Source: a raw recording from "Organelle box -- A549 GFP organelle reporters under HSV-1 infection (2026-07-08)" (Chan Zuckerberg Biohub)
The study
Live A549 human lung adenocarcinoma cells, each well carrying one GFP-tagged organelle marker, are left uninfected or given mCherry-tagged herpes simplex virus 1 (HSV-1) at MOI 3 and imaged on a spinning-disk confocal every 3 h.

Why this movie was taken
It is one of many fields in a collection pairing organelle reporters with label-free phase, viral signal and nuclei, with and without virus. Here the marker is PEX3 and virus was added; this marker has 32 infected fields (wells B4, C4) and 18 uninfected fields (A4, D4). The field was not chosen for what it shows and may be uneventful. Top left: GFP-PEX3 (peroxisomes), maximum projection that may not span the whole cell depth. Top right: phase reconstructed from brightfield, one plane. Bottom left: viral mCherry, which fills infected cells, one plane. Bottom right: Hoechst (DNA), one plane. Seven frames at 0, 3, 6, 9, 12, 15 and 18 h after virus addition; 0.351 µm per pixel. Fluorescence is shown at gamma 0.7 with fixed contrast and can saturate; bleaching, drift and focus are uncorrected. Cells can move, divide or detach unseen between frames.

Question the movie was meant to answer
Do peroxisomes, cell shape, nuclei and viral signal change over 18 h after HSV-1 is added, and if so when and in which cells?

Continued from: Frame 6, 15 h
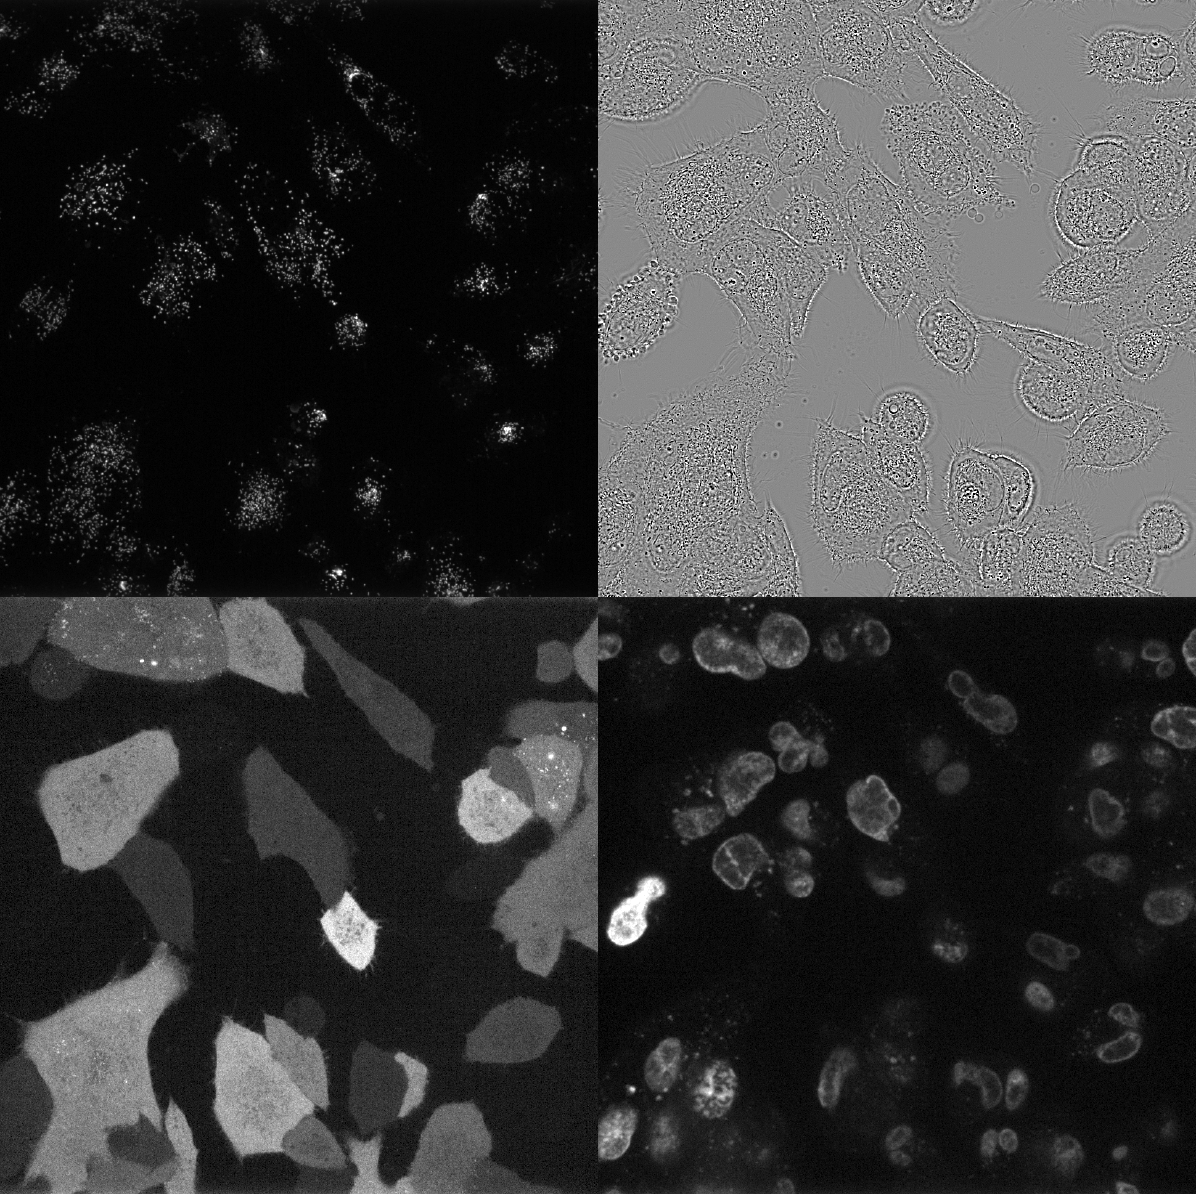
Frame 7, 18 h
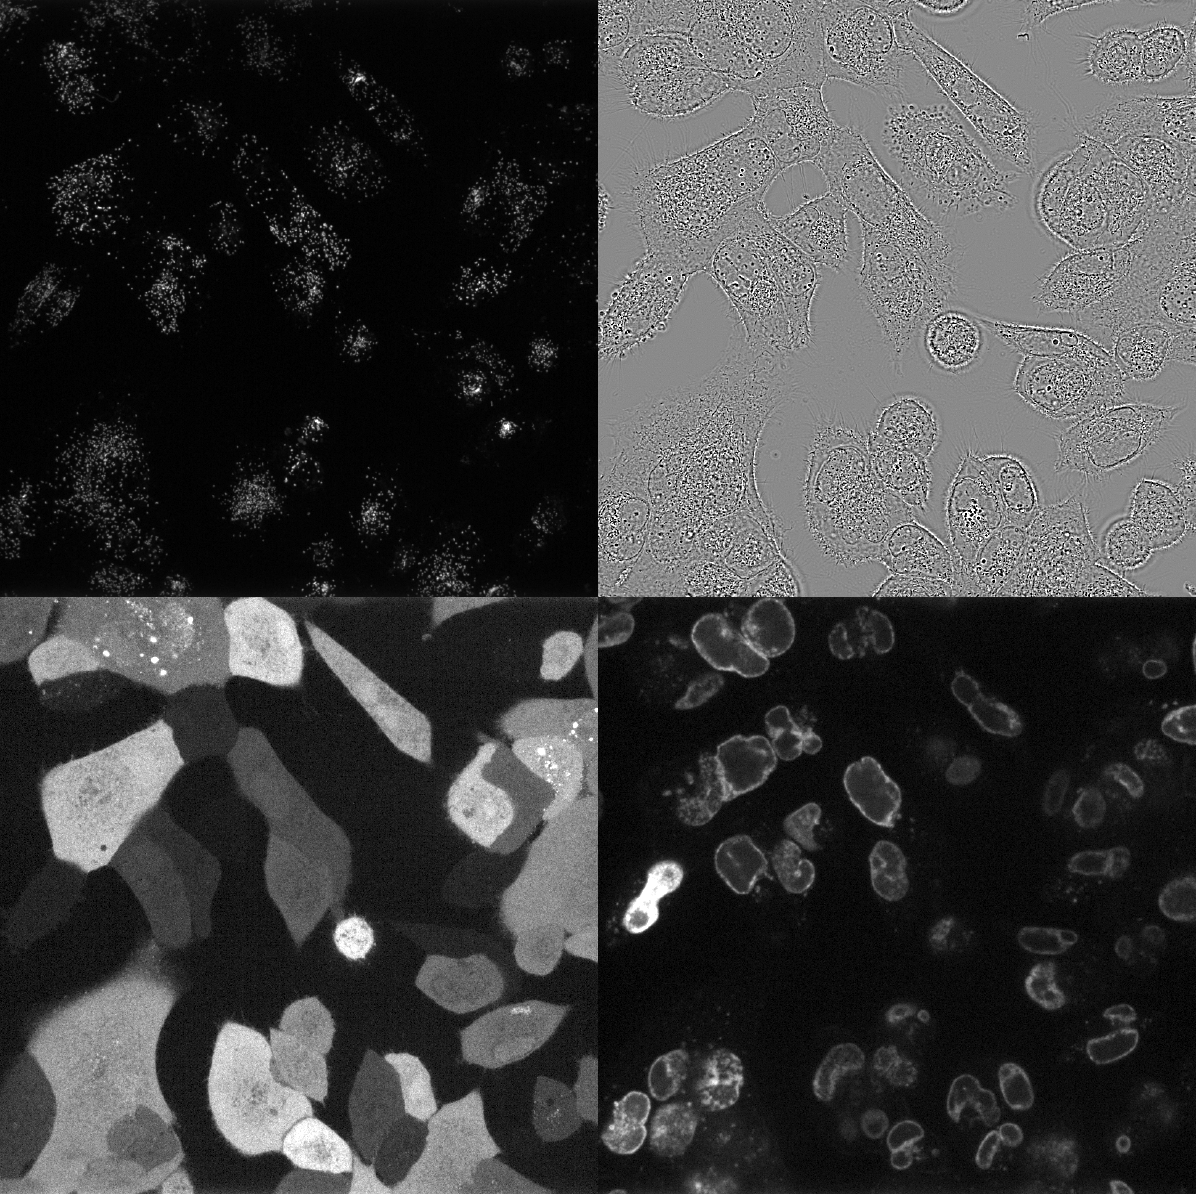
Infection has now reached detectable viral expression in nearly every cell, still at uneven levels. A cell overlapping the dim elongated one went from undetectable to moderate mCherry within 3 h, and the spindle-shaped cell brightened strongly, fitting staggered onset followed by a steep rise. The brightest small cell has pulled into a sphere but keeps its mCherry, so its membrane has probably not ruptured.

Many nuclei are now smooth, Hoechst-poor bodies with thin chromatin rims, as expected if replication compartments have expanded; uninfected nuclei of the same age keep their texture. One isolated cell with a blebbed margin is a useful contrast: it still has no detectable mCherry, and its two nuclei show no rims, so it may have escaped productive infection or lag far behind. The very bright nucleus has acquired dark hollows, and its cell is now faintly mCherry-positive, so it too is probably infected.

Nuclei cluster in the large flat cell and the former notch still matches its brightness, supporting fusion. The touching pair at the edge of the field again shows an outline between its cells, so those probably stayed separate, as most neighbours have. mCherry puncta have enlarged near nuclei.

Cells no longer draw apart, and cell-free space shrinks slightly. Peroxisomes remain punctate, loosening in several spread cells, notably the intertwined pair, without an increase beyond their earlier number.

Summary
HSV-1 appears to turn a spread A549 sheet into separated, virus-expressing cells whose nuclei become dominated by probable viral replication compartments. At 0 to 3 h the cells still moved and narrowed a gap, without detectable mCherry. By 6 h neighbours were retracting and leaving tethers, probably as contraction rose or adhesion weakened, while reporter was barely detectable in one cell. Cell-free space then rose from about 1% to 17% by 12 h and levelled off.

By 9 h about half a dozen cells clearly expressed mCherry and as many carried a trace; one nucleus in the large flat cell had big Hoechst-poor areas between chromatin bands. Expression reached well over a dozen cells by 12 h and nearly all by 18 h, at very unequal levels, as expected if infections start or progress at different times. Many nuclei ended as Hoechst-poor bodies with thin chromatin rims, probably because replication compartments pushed host chromatin outward. Some cells rounded, while others stayed flat or probably fused. Peroxisomes remained separate puncta in most cells, packing or scattering largely with cell shape.

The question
Viral signal clearly changes: absent at 0 h, barely detectable in one cell at 6 h, unmistakable in several at 9 h, and in nearly every cell by 18 h. Nuclear remodelling is convincing in one cell at 9 h, in several at 12 h and widespread at 15 to 18 h. Cell shape changes from about 6 h, including in cells without visible mCherry.

Three uninfected fields kept closing their gaps or stayed closed, with textured nuclei and no mCherry, and two further infected fields opened as this one did. Retraction and nuclear remodelling therefore go with virus, though cells that retract before the reporter shows cannot individually be called infected.

Peroxisomes redistribute, with dense clumps at 6 to 9 h that later loosen. Counted puncta per nucleus do not rise, although HSV-1 has been reported to increase peroxisome numbers (PMC9366835). Total GFP-PEX3 signal roughly halves by 18 h, as in the other infected fields, while uninfected fields change between a 14% fall and a 39% rise as their cells fill the space. Bleaching alone does not explain this; reduced reporter, cell thickening beyond the projected depth or cell loss could. Hoechst fades in uninfected fields too, so its dimming is not a viral effect by itself.

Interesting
1. Rounding can precede detectable reporter. The cell with clumped peroxisomes was round and mCherry-negative at 6 h and positive at 9 h. A second small cell was round at 9 h with only a trace, became the brightest small cell, looked angular at 15 h, then was spherical at 18 h, so rounding may partly reverse. Early viral genes may alter adhesion before mCherry is visible. Identity rests on position. Faster imaging with an immediate-early reporter would test this.

2. The large flat cell probably fused with its neighbour between 12 and 15 h: mCherry filled the former notch at the level of the cell body and nuclei clustered by 18 h. Most neighbours stayed separate, so fusion may need particular contacts or glycoprotein levels. Confidence is moderate; membrane labelling and gB-deficient virus would test it.

3. Bright mCherry puncta appeared in two cells by 12 h and grew near nuclei through 18 h, but not in several cells with brighter diffuse signal. They could be lysosome-held reporter or viral assemblies. The puncta are clear, their identity unknown; LAMP1 and capsid staining would distinguish these.

4. One isolated, blebbed cell stayed without detectable mCherry through 18 h, and its nuclei never formed rims, which ties nuclear remodelling to viral expression within the same field. It may be uninfected, restrictive or late; an immediate-early stain would tell.

